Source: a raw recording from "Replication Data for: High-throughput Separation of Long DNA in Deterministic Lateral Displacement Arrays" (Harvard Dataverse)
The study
The authors drive purified, dye-stained DNA by pressure through PDMS micropillar arrays (deterministic lateral displacement) and examine how DNA length, concentration and flow speed affect its sideways position at the outlet. There are no cells or enzymes.

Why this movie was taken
Fast flow through constrictions can break long DNA. To test for this, phage T4 DNA (166 kbp) was run at the highest pressure, material was collected from the device, and it was run again. This is one recording of that set, which also includes a first pass (12 µg/mL) and another re-run. Here DNA is about 6 µg/mL in 1x TE with Pluronic, at 3000 mbar (about 29 mm/s in the gaps). Grey is widefield fluorescence of an intercalating YOYO dye; pillars are unstained (pitch about 18 µm, gaps 2.8 µm, row shift 1/50). The view is the array outlet; flow is bottom to top (inferred), and sample enters along one side beside DNA-free buffer. 10x, 1.6 µm/pixel; 220 frames, 51.7 ms apart, 50 ms exposure, 24.27–35.60 s of a 60 s recording. Flow start is unknown. Moving DNA is motion-blurred, and apparent pattern motion can be aliased. Brightness is not comparable between movies.

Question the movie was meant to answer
Where across the array width does the re-run DNA leave, and is there any sign of shorter fragments?

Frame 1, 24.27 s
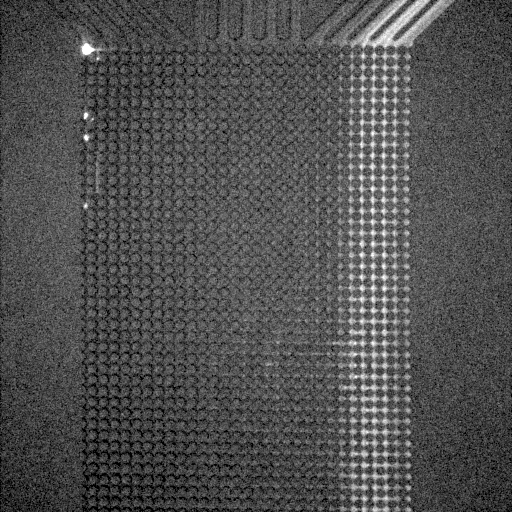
Dye-stained T4 DNA is being pushed through a forest of pillars that acts as a mechanical sorter. Because each row is shifted by 1/50 of the pitch, flow splits into thin streams at every gap. A coil behaving as small stays with its stream and zigzags, keeping its average lateral position, whereas one behaving as large is bumped along the pillar tilt. From the standard rigid-sphere formula the cut-off here is roughly 0.6 µm, below the size of a relaxed T4 coil, but DNA is soft and fast flow can stretch it. The re-run asks whether the first pass cut the molecules: sufficiently short fragments should be bumped less and leave nearer the entry side.

At this moment DNA is already leaving as a compact stream against one side wall, spanning about seven of roughly thirty columns, brightest a few columns in from the wall and feeding the outlet channels on that side. The rest of the width is nearly dark, with no second band. Faint transverse streaks beside the stream may be DNA straying or caught between pillars. Bright spots on the opposite wall are probably stuck DNA or aggregates. Without knowing the entry side, this frame alone cannot establish displacement or intactness. Each exposure averages many fast-moving molecules, so individual lengths are unreadable.

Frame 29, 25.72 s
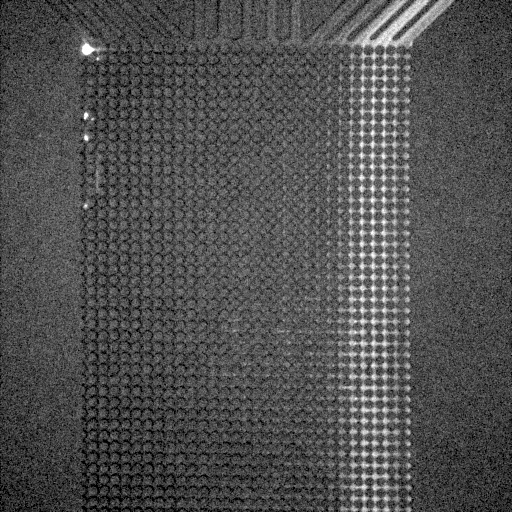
The DNA stream holds its lateral position. Molecules probably cross this view in around a tenth of a second, so the unchanged seven-column band represents many successive batches taking the same exit, not one lingering population. No second band develops, so the re-run DNA gives no sign of a distinct fragment population. That does not prove intactness, because the entry side is unknown and a few fragments could be hidden in the main stream.

The faint transverse streaks beside the stream come and go at different rows, concentrated in the lower half of the view and reaching several columns into the dark side. This argues against my earlier alternative that they are caught DNA: they are more likely molecules straying briefly in the slower spaces between successive pillars, perhaps pushed by unsteady elastic flow from stretched DNA. Their lengths cannot be read. The spots on the opposite wall stay fixed, supporting stuck material.

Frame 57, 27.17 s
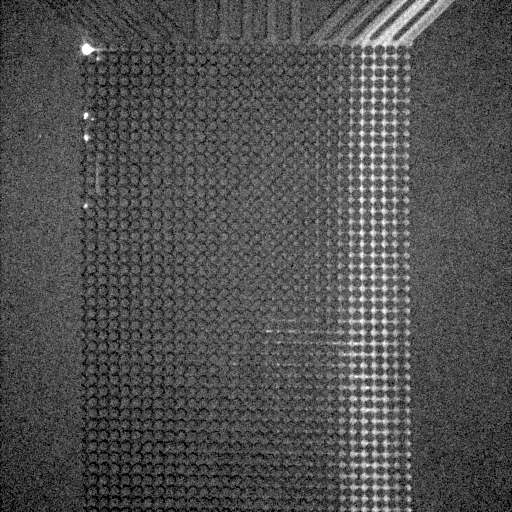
The array keeps delivering T4 DNA to the same exit: the stream occupies the same columns beside the same wall and feeds the same channels, so its average lateral position is unchanged. There is still no separate band of shorter fragments.

The leakage at the stream's inner edge is as strong as before. Transverse streaks are redrawn from one exposure to the next but recur in the same belt of rows; several now join the stream and reach about seven columns, roughly 130 µm, while isolated spots lie up to about fourteen columns in. Fully stretched T4 DNA is about 56 µm, somewhat longer with dye, so a streak of 130 µm cannot be one stationary molecule; it is probably several molecules, or one moving sideways during the exposure.

Their recurrence in one belt suggests a local flow disturbance, perhaps a partial blockage or elastic instability of the stretched DNA. Nearer the outlet the stream is not visibly widened, so the strays either rejoin it or are too dilute to see in most exposures. The streaks are not evidence of breakage.

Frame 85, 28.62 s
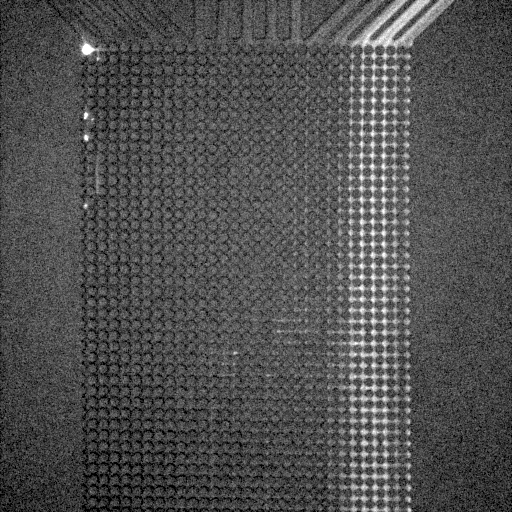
The array still sends the DNA to the same exit: the main band stays about seven columns wide against the same wall, with no second band, so there is still no sign of a distinct population of shorter fragments.

The leakage also continues as a fluctuating state. The transverse streaks keep re-forming over the same stretch of rows, changing length and row each time, and a compact bright spot now lies about ten columns (roughly 180 µm) inside the band's edge. Such spots appear intermittently, so they are probably molecules or small clusters briefly slowed between pillars.

Bumping cannot bring strays back: the pillar columns here run parallel to the side walls, and even a 1/50 tilt would shift a molecule only about half a column over the rows left before the outlet. Some strays clearly do not rejoin the band: in several exposures of this interval a faint line runs along the flow between the belt and the outlet, mostly four to six and sometimes nine columns from the band. Molecules passing there are few and fast, so they leave little signal. This fits a local flow disturbance, elastic or from a partial blockage, better than sorting by length.

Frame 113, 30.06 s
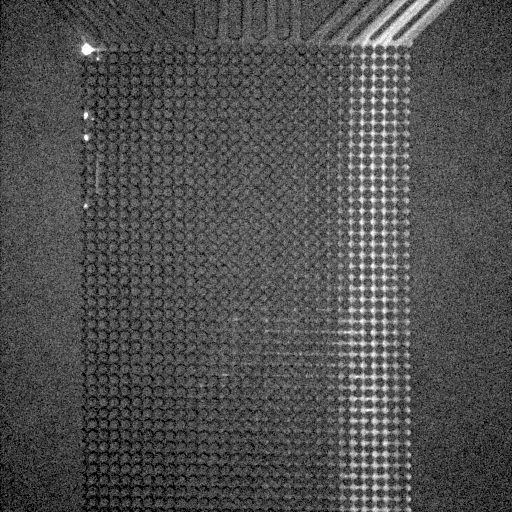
The DNA keeps leaving by the same exit. Its band still spans about seven columns against the same wall, with no second band, so there is still no sign of a distinct fragment population.

The disturbance beside it keeps turning over without growing or fading overall. The compact spot ten columns inside the band's edge is absent from that place in the next exposure, so that DNA stayed for no more than about 0.05 s, unlike the fixed material on the far wall. Streaks are redrawn at each exposure, and at the end of the interval several again reach seven columns or more from the band. DNA carried by the main flow should pass many rows in one exposure, so a signal confined to one row suggests DNA moving sideways, or briefly slowed, between successive pillars.

Inside the band, short transverse bars sit at fixed passages between successive pillars in these rows, often beside passages that stay dark. Debris lodged in the dark passages could push DNA through their neighbours, which favours an anchored, partial blockage as at least part of the cause, although elastic effects of stretched DNA could amplify it.

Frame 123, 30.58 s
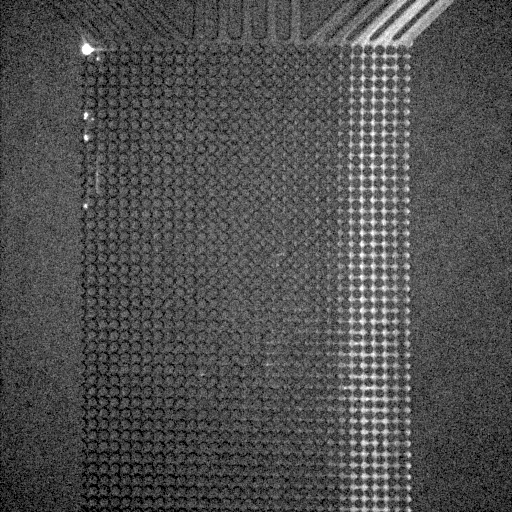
The DNA keeps leaving by the same exit while its leakage into the dark side continues. The band and the outlet channels it feeds have not moved and no second band appears, so this half second adds no sign of a distinct fragment population.

Beside the band, the strays form a new pattern in every exposure, reaching far inward in some and looking faint in others, including now. Molecules probably cross the view several times over in this interval, so the disturbance outlasts any one batch of DNA and is not a passing clump. Because the pattern keeps no memory from one exposure to the next, these differences are chance sampling of a steady leak; strays commonly lie ten or more columns in, with no fixed limit.

Short transverse bars persist at fixed passages inside the band, so the stream itself is steadily disturbed there. A faint spot several rows nearer the outlet lies on weak lines running along the flow five to six columns from the band, so some strays are probably carried onward without rejoining.

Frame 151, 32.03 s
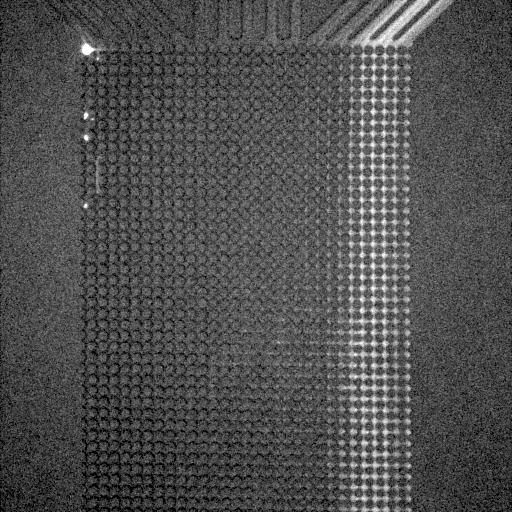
The DNA still leaves by the same exit, in a band of about seven columns with no separate second band, so this interval adds no sign of a distinct fragment population.

The leakage is steady in strength and place. Streaks reach about ten columns inward (roughly 180 µm) in a typical exposure, and isolated spots lie farther in, with each exposure showing a new pattern in the same rows.

Its inner edge is often slanted: rows farther upstream hold DNA farther from the band, while rows nearer the outlet hold it closer. If flow runs as inferred, this would fit transverse flow drawing strays back toward the band, although these snapshots cannot follow one molecule. In other pillar arrays, concentrated long DNA forms waves or fluctuating zig-zag patterns through elastic stress (PMC10893274), and inside such waves the local flow differs in direction from the bulk flow and can improve or spoil sorting (PMC10603618). Those waves were studied above the overlap concentration, whereas this sample is dilute, so a weak, local version is only possible here; a partial blockage remains equally plausible.

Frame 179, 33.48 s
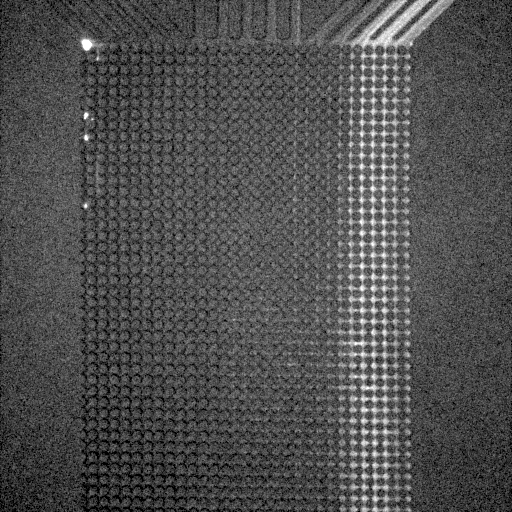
The T4 DNA still leaves by the same exit, in the same seven-column band with no second band, so these successive batches add no sign of a distinct fragment population.

At the far wall, the stuck clump in the outlet corner starts to give way. It loses part of its bright area in one step near 32.4 s, then shifts toward the outlet in a second step near 33.1 s, about 7 µm in all. Flow is probably peeling it from its anchor; its motion supports the inferred flow direction.

Beside the band, the disturbance keeps turning over in its usual rows. Some exposures show streaks about ten columns inward, others a strong streak only a few columns long. The slanted front is not seen in every exposure: at some moments, including now, rows nearer the outlet hold DNA farther from the band. A very faint line along the flow, about four columns from the band, extends toward the outlet in this exposure and probably marks strays leaving without rejoining. Such dilute leakage reflects the disturbance and need not mean shorter DNA.

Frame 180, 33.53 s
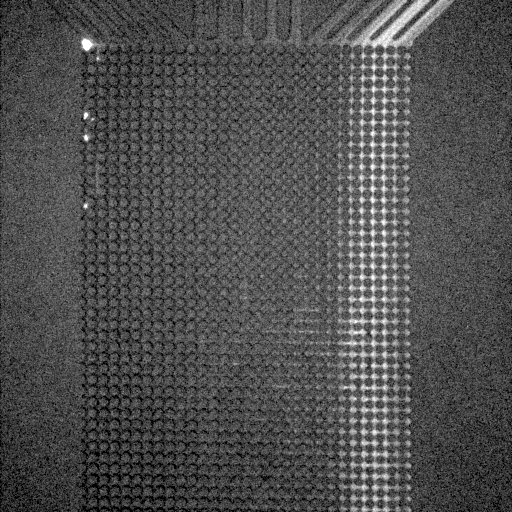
Within one exposure step, the pattern of strays beside the stream is redrawn. DNA that was faint and scattered now forms sharper streaks in several neighbouring rows, reaching roughly seven columns inward, and two of these rows lie slightly nearer the outlet than the strongest streaks a moment ago. Main flow should carry a molecule past many rows in this time, so the streaks are probably made by fresh DNA rather than by one group drifting along or lingering.

Some streaks are separate from the band and only about 30–40 µm long. A single stretched T4 molecule could be that long, but so could a moving, partly extended coil, so this says nothing reliable about fragments. The faint line along the flow is gone in this exposure, as expected if it marked one or a few molecules crossing to the outlet in less than about 0.1 s; strays therefore leave in brief passages rather than as a steady visible stream. The exit band is unchanged.

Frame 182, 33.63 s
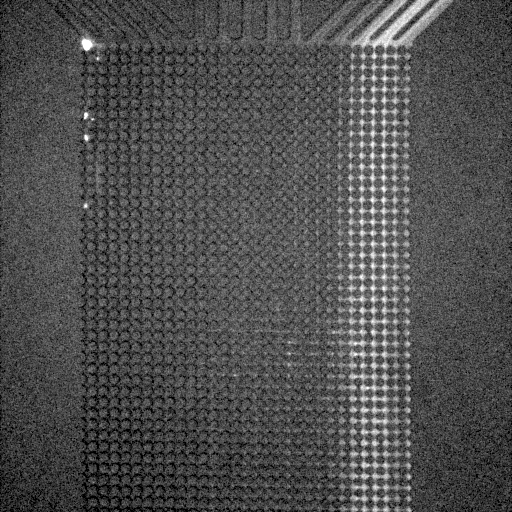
The disturbance beside the DNA stream renews itself from one exposure to the next, while the exit is unchanged: the band still spans about seven columns with no second band. Two exposures replace the outer streaks completely, one faint line in the new pattern reaching well beyond seven columns, and different rows are brightest at the band's inner edge each time. The belt stays in place while its contents change, which fits fresh DNA entering a fixed disturbance; the change of row need not be a movement.

Among the strays, spots now line up in one column over about three successive rows, roughly four to five columns from the band. They may mark DNA carried along the main flow and slowing between pillars, although separate molecules could also line up. Short transverse bars persist at fixed passages inside the band, so the stream itself remains disturbed there. Neither feature reports DNA length or indicates breakage.

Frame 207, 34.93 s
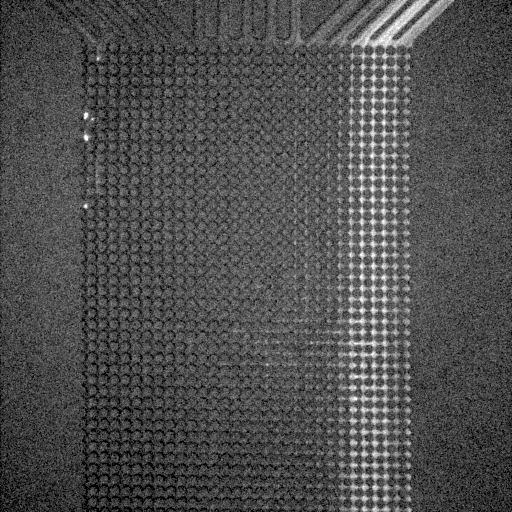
A stuck clump of DNA lets go at the far wall: the brightest spot, in the outlet corner, creeps slightly toward the outlet through most of the interval, then dims by about half in one exposure and is gone in the next, within about 0.1 s near 34.8 s, while its smaller neighbours stay. Such abrupt, complete loss after movement fits detachment into an outlet channel better than gradual bleaching, though its departure is not seen. The main band does not shift, so this deposit was probably not steering it.

Beside the band, the streaks keep changing in the same belt, commonly reaching ten columns or more. In a few exposures, including now, faint lines run along the flow between that belt and the outlet, mostly four to five columns from the band, so some strays leave without rejoining, at least intermittently. Similar faint lines also appear upstream of the belt, so a little DNA is already off the band before reaching it, and the belt need not be the only source. The length of these strays is unreadable. The seven-column exit is unchanged.

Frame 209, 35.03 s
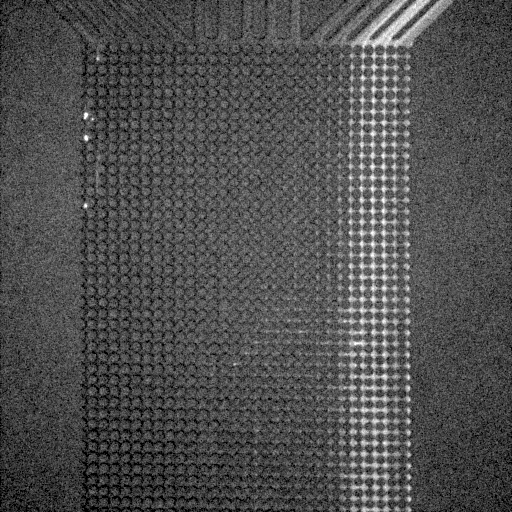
The disturbance beside the stream changes completely in each of two exposures, while the T4 DNA keeps leaving by the same seven-column exit with no second band. The streaks first look short and broken, then long again, in the same belt. Since nothing carries over from one exposure to the next, the strays are probably swept on within about 0.05 s and replaced, and the changes do not show a cycle of collapse and recovery. A fixed local cause would readily explain the constant place, although fluctuating elastic stress could still set the timing.

The present streaks have a slanted inner front: DNA sits progressively farther from the band in more upstream rows, ending in a compact spot about ten columns in. The slant is recurrent but not constant, and it does not show which way molecules move.

The lines leading from the belt toward the outlet have largely faded. That fits a few strays being flushed out in roughly one transit time, so visible leakage to the outlet is intermittent. It gives no evidence of shorter fragments.

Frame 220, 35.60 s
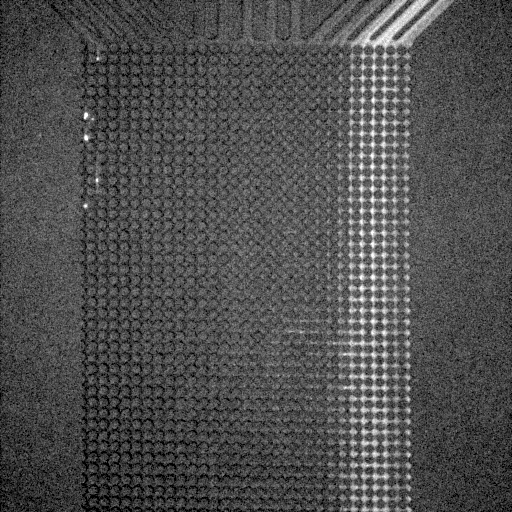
Near the far wall, a small bright spot appears on a faint strand running along the flow at about 35.2 s and stays in place for the remaining 0.4 s. It is probably DNA newly caught on a stuck strand, so that deposit is still changing.

The T4 DNA keeps its exit, and the strays beside it keep changing from one exposure to the next. Streaks reach about ten columns in most exposures, and isolated spots lie about 13 columns (roughly 230 µm) inside the band's edge, as in earlier intervals, so the leakage is neither growing nor dying away. The slanted front appears again in some exposures. Bright bars at the band's inner side sit at fixed passages a few rows apart, beside passages that stay dark; that fits lodged debris, with elastic fluctuations possibly adding to it.

Across the recording the re-run DNA leaves in the same seven columns with no second band, so there is no sign of a distinct fragment population. That steadiness is not proof of intactness, which needs the entry side and a comparison with the first pass.

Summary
The pillar array sorts DNA mechanically. Each 1/50 row shift lets coils behaving as small zigzag with the flow, while coils behaving as large are bumped aside; fast flow can blur this by stretching them. From 24.27 to 35.60 s, re-run T4 DNA leaves in one band about seven of roughly thirty columns wide, against one side wall, through the same outlet channels. Molecules probably cross the view in about 0.1 s, so this is a steady state of many batches.

Beside the band, DNA strays sideways in one belt, mainly about 18 to 30 rows before the outlet. The streaks typically reach ten columns, with spots to thirteen or fourteen, from start to end; they neither grow nor fade. Each exposure shows a new pattern with no memory of the last, so this DNA is not caught. Single-exposure lines along the flow, in about one frame in six, show some strays leaving without rejoining; similar lines upstream show that some arrive already off the band. At the far wall, a bright clump loses part of itself near 32.4 s, steps toward the outlet near 33.1 s and is lost near 34.8 s.

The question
Partly. The exit position is clear: about seven columns against one wall, unchanged at 24.27, 28.62, 32.03, 33.63 and 35.60 s. No second band appears, so I see no sign of a large, distinct fragment population within this recording.

Intactness is not shown, and the comparison is not reassuring. In the first-pass movie the brightest stream leaves three to five columns from the opposite wall, with dimmer DNA across the rest of the width. In re-run 2.1 the DNA leaves as a broad mid-width band, about 14 columns wide. Row tilt has the same sense in all three movies, and wall deposits match between the two re-runs, so mirrored views are unlikely. If DNA enters on this movie's exit side, it was hardly displaced, as shorter DNA would be; but the entry side is unknown, and two re-runs of nominally the same sample disagree. Inlet flow balance, concentration or the inferred file order could explain that as well as breakage. A length measurement is needed.

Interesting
1. The belt of sideways strays is fixed in place but random from exposure to exposure. Inside the band, several passages between successive pillars stay dark throughout, often near bright ones, which suggests lodged debris. Yet the other two recordings also show transverse streaks, strongest in other rows, so debris is unlikely to be the whole cause. In related work long DNA formed elastic waves whose local flow differs from the bulk direction (PMC10603618), at higher concentration. I am confident of the recurrence, unsure of the cause. Test: image the belt at high magnification with tracer beads while varying pressure and DNA concentration; debris should stay put, an elastic effect should fade with dilution or slower flow.

2. A thin strand along the flow near the far wall is roughly 60 µm long, close to one stretched, dyed T4 molecule. Re-run 2.1 has a strand with a bright blob at nearly the same place, so it is more likely residue of an older deposit than a single molecule from this run. At 35.2 s it gains a spot. Moderate confidence. Test: stop the flow to see it recoil, and compare its brightness with single T4 molecules.

3. The corner clump moves about 7 µm toward the outlet before disappearing within 0.1 s, which favours detachment over bleaching and fits the inferred flow direction. Fairly confident, though its departure is unseen. Released aggregates could contaminate collected fractions. Test: film the outlet channels faster and check fractions for aggregates.

